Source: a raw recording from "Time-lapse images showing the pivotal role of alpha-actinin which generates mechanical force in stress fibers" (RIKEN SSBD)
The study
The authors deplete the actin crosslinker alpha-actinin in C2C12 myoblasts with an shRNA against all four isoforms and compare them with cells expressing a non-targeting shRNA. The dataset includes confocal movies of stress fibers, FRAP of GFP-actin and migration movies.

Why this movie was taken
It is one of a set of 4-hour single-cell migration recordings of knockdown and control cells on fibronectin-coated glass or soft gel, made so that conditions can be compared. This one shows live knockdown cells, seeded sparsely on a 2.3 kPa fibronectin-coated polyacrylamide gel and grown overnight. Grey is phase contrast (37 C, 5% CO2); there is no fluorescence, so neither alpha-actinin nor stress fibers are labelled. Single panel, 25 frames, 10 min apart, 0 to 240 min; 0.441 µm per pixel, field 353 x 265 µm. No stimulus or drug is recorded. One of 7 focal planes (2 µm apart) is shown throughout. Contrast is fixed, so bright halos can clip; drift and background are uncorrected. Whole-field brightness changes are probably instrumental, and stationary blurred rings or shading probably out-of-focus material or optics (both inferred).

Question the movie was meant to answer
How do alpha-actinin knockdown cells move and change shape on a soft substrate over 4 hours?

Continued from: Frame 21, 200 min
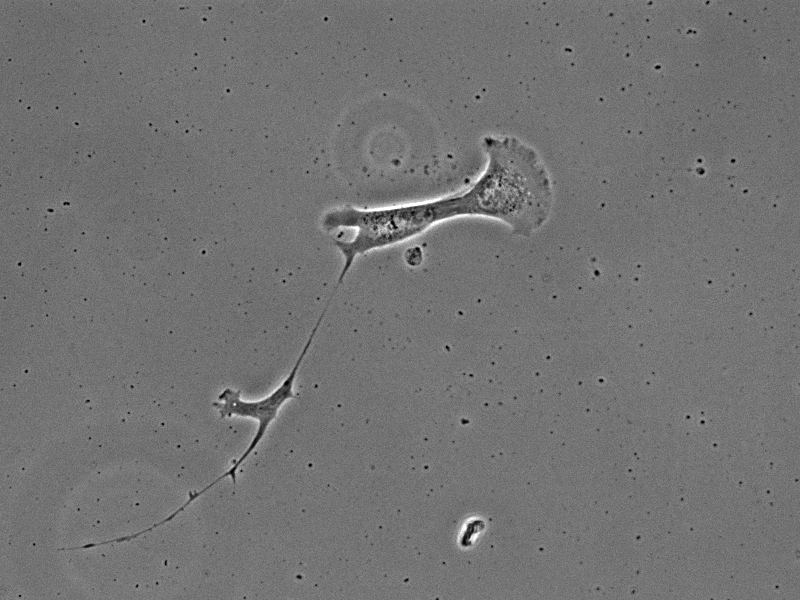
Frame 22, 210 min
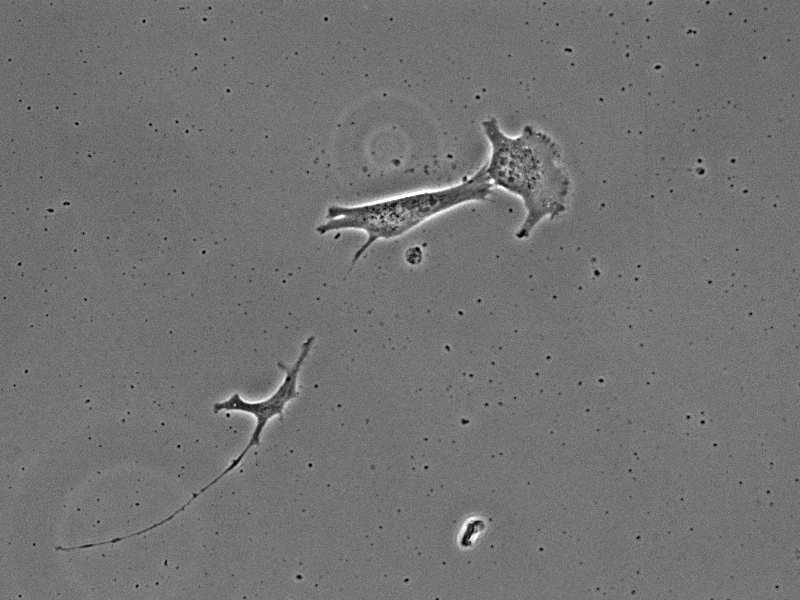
The lower daughter has apparently shed its tail. The thread has parted, leaving a gap of about 30 µm between a tapered stub on the body and a branched fragment still gripping the gel. Tension on a thinned thread probably snapped it, since the tail root jumps about 11 µm toward the body, though an invisible membrane tether could remain. The fragment's dense far end reappears where it lay at 160 min, so that attachment probably never slipped. The fragment is presumably anucleate, yet its severed arm has thickened along the old path and grown a spur. This suggests that its actin machinery still works locally; in earlier work, enucleated cells could still polarize and migrate [PMC7500557].

The daughters now share a visible boundary, with a bright cleft and the lower daughter's ragged front against the leader's rear. Abscission looks more likely, but a fine bridge could persist. The leader's body advances over 10 µm while its sister follows by only about 5 µm, so any towing has weakened.

The leader's crescent is breaking up: its edge still advances about 8 µm, but two side arms now flank it, with concave margins between that suggest contraction against adhesions.

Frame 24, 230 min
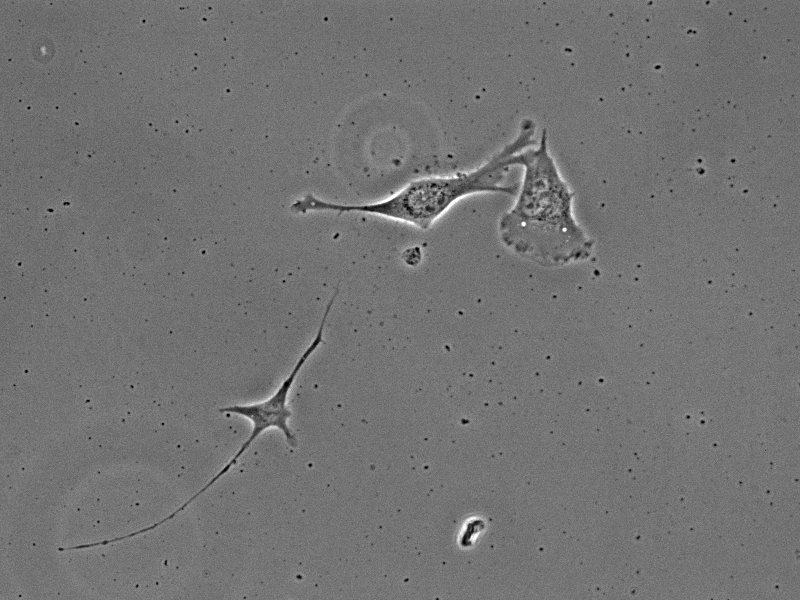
The leading daughter has turned instead of losing its front, so the crescent breakup I described at 210 min was the start of a change in direction. By 220 min the old outer margin has withdrawn, and the lower side arm has opened into a fan over 30 µm wide, roughly at right angles to the earlier path. The nucleus-bearing body follows by about 20 µm in all, leaving a tapered rear spike, and two phase-bright vesicles, probably macropinosomes, lie behind the lamella.

Its sister reabsorbs the tail stub and becomes bipolar. A gap at 220 min separates much of its forked front from the leader, further favouring abscission, but by 230 min its arms touch the leader again. Its body moves about 13 µm that way while an opposite arm extends about 10 µm, so the tandem movement has loosened.

The tail fragment remains active: its severed arm spreads a ruffled tip at 220 min, then carries a fine process about 22 µm beyond it. This is either new protrusion or regrowth along a leftover tether. Its far end still holds.

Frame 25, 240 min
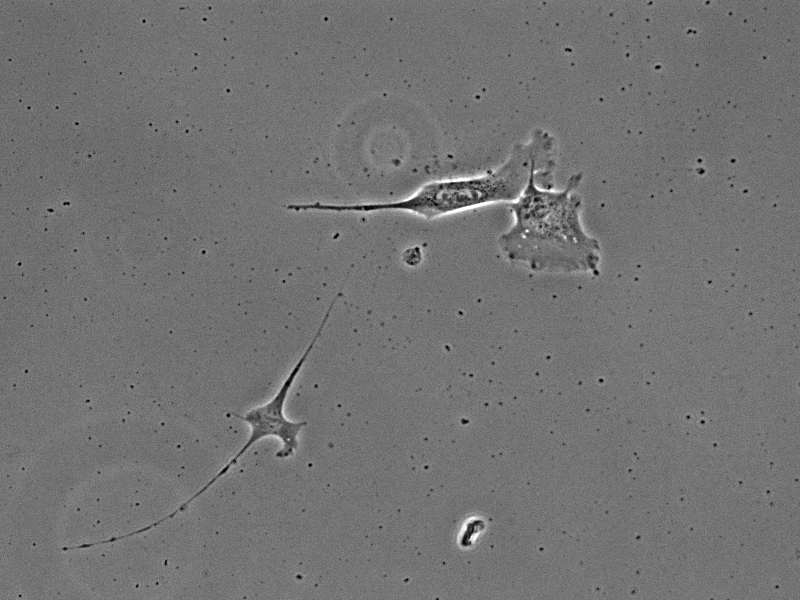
The lower daughter has resolved its bipolar state into one front: its forked arms have merged into a broad, ruffled lamella that apparently reaches past the leader's rear spike, and its body follows by about 14 µm. The opposite arm, which I described as extending, has lost its paddle and become a thin, straight tail whose tip holds, consistent with contraction against a remaining adhesion. Overlapping sheets suggest that contact has not stopped protrusion, though they again hide any residual bridge.

The leader keeps its new direction. Its lamella widens to about 44 µm and advances 3-4 µm while the rear spike withdraws about 14 µm, and more phase-bright vesicles, probably macropinosomes, gather behind it.

The tail fragment still ruffles and remodels its spurs. Its kinked arm pulls straight between a nearly fixed tip and the fragment's body, so it apparently generates tension without a nucleus.

Division interrupted this migration record, and without a control, none of this behaviour can be assigned to alpha-actinin loss.

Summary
The myoblast crawls by balancing actin-driven protrusion, adhesion to fibronectin and contraction. Until about 130 min it spread sheets along several arms, while opposing attachments held the body almost in place. Arms shortened either gradually or in jumps, as expected when adhesions slip or release under tension, and a particle beside one arm was dragged inward (60-70 min). A ruffled flank briefly drew the body after it at 120-130 min. By then the nucleoli had gone, a likely sign of prophase. The cell lost its sheets, rounded up by 150 min and divided by 160 min, keeping two long processes throughout. The upper daughter respread first along its inherited arm, at 170 min, and the lower one followed by 180 min. The leader formed a broad crescent lamella at 190 min and turned by 230 min. Its sister shed the tail near 210 min, became briefly bipolar, and followed with a single front and a thin rear by 240 min. The tail fragment, apparently without a nucleus, kept protruding and pulling. Final separation of the daughters was not resolved.

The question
The movie answers this partly. Before mitosis, this knockdown cell changed shape greatly but travelled little: its nucleus wandered at most about 25 µm from its start, and its body ended about 17 µm away at 150 min, with several competing arms and no lasting front (0 and 60 min). After division, both daughters polarized and moved farther. By 240 min the leader lay roughly 90 µm, and its sister roughly 60 µm, from the mother's position at 150 min (190 and 240 min). These cells can therefore still protrude, contract, divide and migrate on soft gel. However, division interrupts the track, only one lineage is seen, and neither alpha-actinin nor a control is shown in this movie. In companion recordings, one non-targeting cell on the same gel also carried several arms, and another divided between retained processes with unequally respreading daughters. Neither the branching nor the speed can therefore be attributed to knockdown.

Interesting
1. Sheets appeared to move outward along arms at about 2-3 µm/min (20-120 min), sometimes leaving branches. They may be actin waves that supply material to the tips; waves along neurites travel at the same speed [PMC4805541]. I am moderately sure, since collapse and regrowth could look similar at 10-min sampling. Imaging LifeAct every few seconds, with Arp2/3 inhibition, would test this.

2. The shed tail ruffled, grew processes and straightened an arm for at least 30 min. Local actin and myosin may work without a nucleus. Its activity is clear, but full separation is less certain, because a fine tether could persist. A membrane dye, a DNA stain, laser severing and traction microscopy would test this.

3. The cell divided along its two retained processes, and its daughters then moved with broad fronts. Retained adhesions may orient the spindle [PMC4910015], though the old long axis alone could do so [PMC7521479], and mitosis may reset a stalled polarity. The control division resembles this one, so neither step seems to need alpha-actinin loss. Both ideas remain tentative from so few divisions. Imaging spindles and adhesions in many knockdown and control divisions, with laser-cut processes, would test this.

